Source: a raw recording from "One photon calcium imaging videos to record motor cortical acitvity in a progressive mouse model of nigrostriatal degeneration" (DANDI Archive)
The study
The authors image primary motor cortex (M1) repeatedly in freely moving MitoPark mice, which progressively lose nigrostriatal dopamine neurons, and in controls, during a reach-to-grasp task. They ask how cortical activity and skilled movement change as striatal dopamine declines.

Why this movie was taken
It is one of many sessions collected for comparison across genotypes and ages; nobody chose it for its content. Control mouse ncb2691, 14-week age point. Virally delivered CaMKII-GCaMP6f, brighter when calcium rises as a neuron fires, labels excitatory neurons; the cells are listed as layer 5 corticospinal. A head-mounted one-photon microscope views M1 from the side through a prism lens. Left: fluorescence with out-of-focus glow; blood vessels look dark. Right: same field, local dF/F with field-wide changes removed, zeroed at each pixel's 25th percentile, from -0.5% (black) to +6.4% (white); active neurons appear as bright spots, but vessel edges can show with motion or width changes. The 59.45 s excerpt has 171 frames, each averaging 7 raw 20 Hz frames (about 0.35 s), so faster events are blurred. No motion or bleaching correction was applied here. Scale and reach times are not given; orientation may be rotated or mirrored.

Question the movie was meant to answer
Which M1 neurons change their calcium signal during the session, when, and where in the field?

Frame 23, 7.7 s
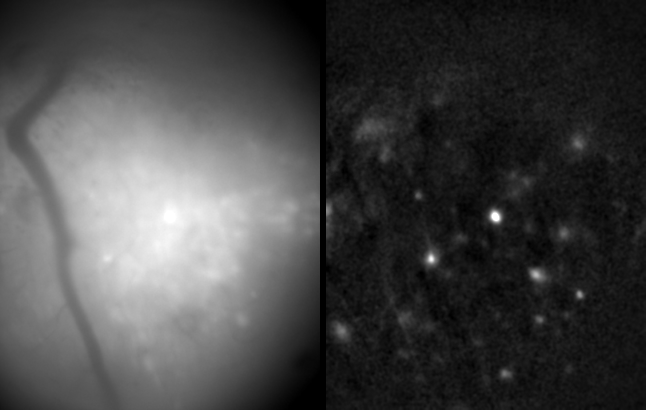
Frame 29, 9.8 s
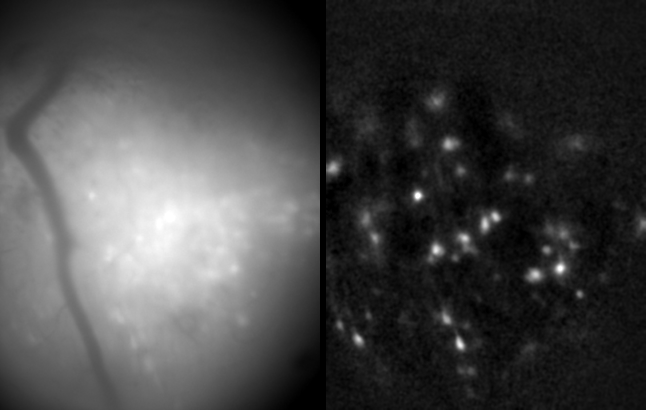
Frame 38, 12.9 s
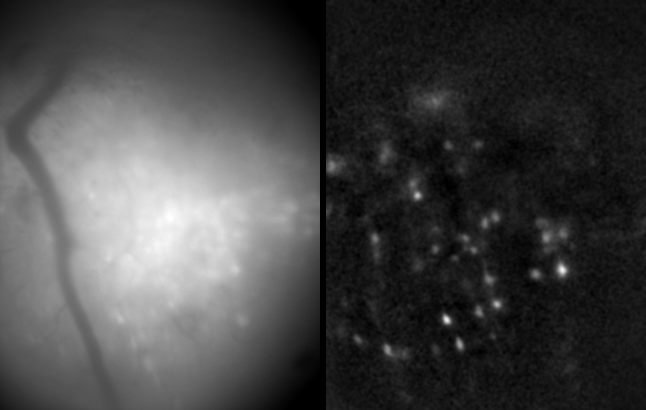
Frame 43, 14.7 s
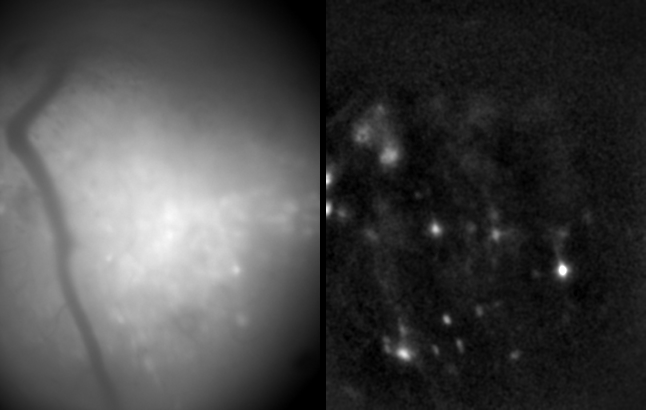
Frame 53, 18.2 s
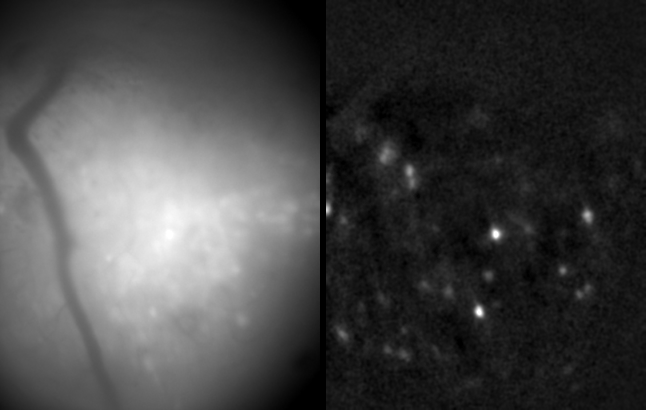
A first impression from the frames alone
A loosely stable corticospinal core re-ignites as a unit in more than a dozen graded pulses within a minute. The frames show the same compact sources brightening together in the same places at about 2.8, 5.9, 8.7-11.9, 19.2, 21.7-23.8, 35.0, 41.6-42.3, 53.5 and 57.0 s, with near silence or other cells between. The summary reports that co-activity varies more than shuffled single-cell timing predicts here, and that excerpts from two other control mice and from this mouse at 18 weeks did not pass the same test. Established knowledge: layer 5 cells share premotor, thalamic and upper-layer input. Inference: shared drive recruits a preferred subnetwork, possibly with repeated movement. Field-wide subtraction and vessel darkening during several waves leave a partly optical or behavioural cause open.

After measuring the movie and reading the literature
Same motor cortex cells pulse together weeks later
In one healthy mouse, 27 scattered motor cortex cells lit up together again and again within a minute, and 16 of them took part in a jointly pulsing group in a one-minute recording labelled four weeks later.

Not tested first: reach times, behaviour and whole-session data are missing, so cause is open; 'corticospinal' is unproven because the red label is not in the file; persistence across ages could be examined in one mouse only.

Motor cortex cells in this control mouse do not fire as independent flickers. After registering the movie and subtracting local background, one group of 27 of 122 spots stands out. It brightens in nine clear pulses, plus several weak ones, and is almost silent between: 52-85% of its cells join each clear pulse, against 11-21% of the rest. A group defined in one half of the clip stays correlated in the other at r about 0.5, where random cells reach at most 0.17. The first reader's observation is confirmed, except that the group is scattered across much of the field and the pulse count depends on threshold.

Could the recording make it? Averaging seven frames blurs timing but cannot select the same scattered cells, and the effect is in the left panel, before the field-wide subtraction used for the right one. At 14 weeks the pulses coincide with small image movements (r 0.62), which explain up to 41% of the group signal; correlation falls from 0.56 to 0.41 when nuisance signals are removed but does not vanish, and non-cell spots nearby show none. Pulses decay over 1.3-2.0 s, like calcium.

The same mouse at 18 weeks, said to fail the test, passes it. It holds a 25-cell group that pulses four times in about 12 s and is then quiet for the last 38 s. With fields aligned without using timing, 16 of 27 core cells follow that group, against 15 of 95 others; the reverse count is 13 of 25 against 14 of 140. Shifted alignments, neighbouring cells, competition among clusters and motion regression do not produce this.

The limits are real. Eleven core cells do not follow, five of them negatively. Without the nine best cells the rest are not significant. Outside the single 18-week bout the core is not correlated. The 18-week pulses show no link to image motion. The data fit the same cells being recruited by a repeated behaviour at least as well as a standing unit. Excerpts of one minute may have missed other groups.

Among six movies, only the main one has a large group recurring through the whole minute. The source paper reports correlations and stability of movement tuning, not persistence of partners, in the passages read. Visual cortex ensembles lasting 46 days are known; only deep motor cortex is new. The decisive step is whole-session extraction aligned to reach video across ages and mice.

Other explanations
1) Motion or focus shift brightening cells of one plane, which could recur across sessions. For: at 14 weeks motion terms explain 41% of core variance, and vessel-edge gain away from cells has r about 0.4. Against: total shift at most 0.5 px; core r 0.41 after regressing out motion, vessel gain and light, and 0.47 in low-motion frames; interleaved cells of similar baseline contrast do not join; asymmetric kinetics; no relation to motion at 18 weeks. About 7% as main cause; z-motion was not measured directly.
2) Shared neuropil or haze. For: raw light in the lower left also rises with the core. Against: non-cell spots r 0.013, flat distance dependence, spatially matched neighbours null. About 5%.
3) Chance overlap of slow transients: rejected by shuffles and split halves. Below 1%.
4) Repeated similar movement recruits the same movement-tuned cells, with no intrinsic unit. Fully compatible; favoured by the lack of core correlation in the 18-week quiet period.
5) Registration accident, regional effect or choice of the best-matching cluster: rejected by offset scans, neighbour sets and best-of-8-clusters permutation.

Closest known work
Nearest opened paper: PMC8376248 (passages). Mouse V1 layer 2/3 ensembles last up to 46 days with about 68% of neurons kept in stable ensembles. Same: co-active membership persists for weeks, with part of the cells exchanged. Differs: visual cortex, layer 2/3, two-photon, several mice and sessions. What is left as new is only the place: deep M1 of a freely moving mouse, in one animal.
PMC13252005 (source, opened): same mice; stability of movement tuning category, not of co-activity.
PMC6757377 (opened, passages): corticospinal cells in slices form synchronous modules, with synchrony independent of distance. Differs: in vitro, one time point.
PMC10175564 (opened, passages): corticospinal co-activity during learned forelimb pulls. Differs: trial-based.
PMC13278330 (opened, passages): layer 2/3 drift over 47 days including motor cortex, with no persistent stable component. Differs: spatial tuning, not partners.
PMC10601372 (abstract only, not opened): layer 5 IT cells stably encode skilled movement.

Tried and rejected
The first reader's statement that two other controls and this mouse at 18 weeks fail the co-activity test did not hold: 18 weeks and one other control pass at p=0.002. I withdrew my own earlier reading that only the core is preserved, for lack of power. One-to-one matching is thin: 6 of 27 core cells match; all 6 fall in one 18-week cluster under the mean-image alignment (r 0.84), 5 of 6 under the activity-map alignment (r 0.54). Alignments differ by several px and block residuals reach 2 px; all three show the effect (0.17-0.21). Anticorrelation of other cells with the core (r -0.44) was not kept because annulus subtraction could cause it. Order within a pulse was not tested (0.35 s frames). The first motion run failed on a library argument. The 14-week session_id reads 15w_ncb2991 against subject ncb2691: the mean-image match (r 0.76) supports the same mouse, but the interval may not be exactly four weeks.

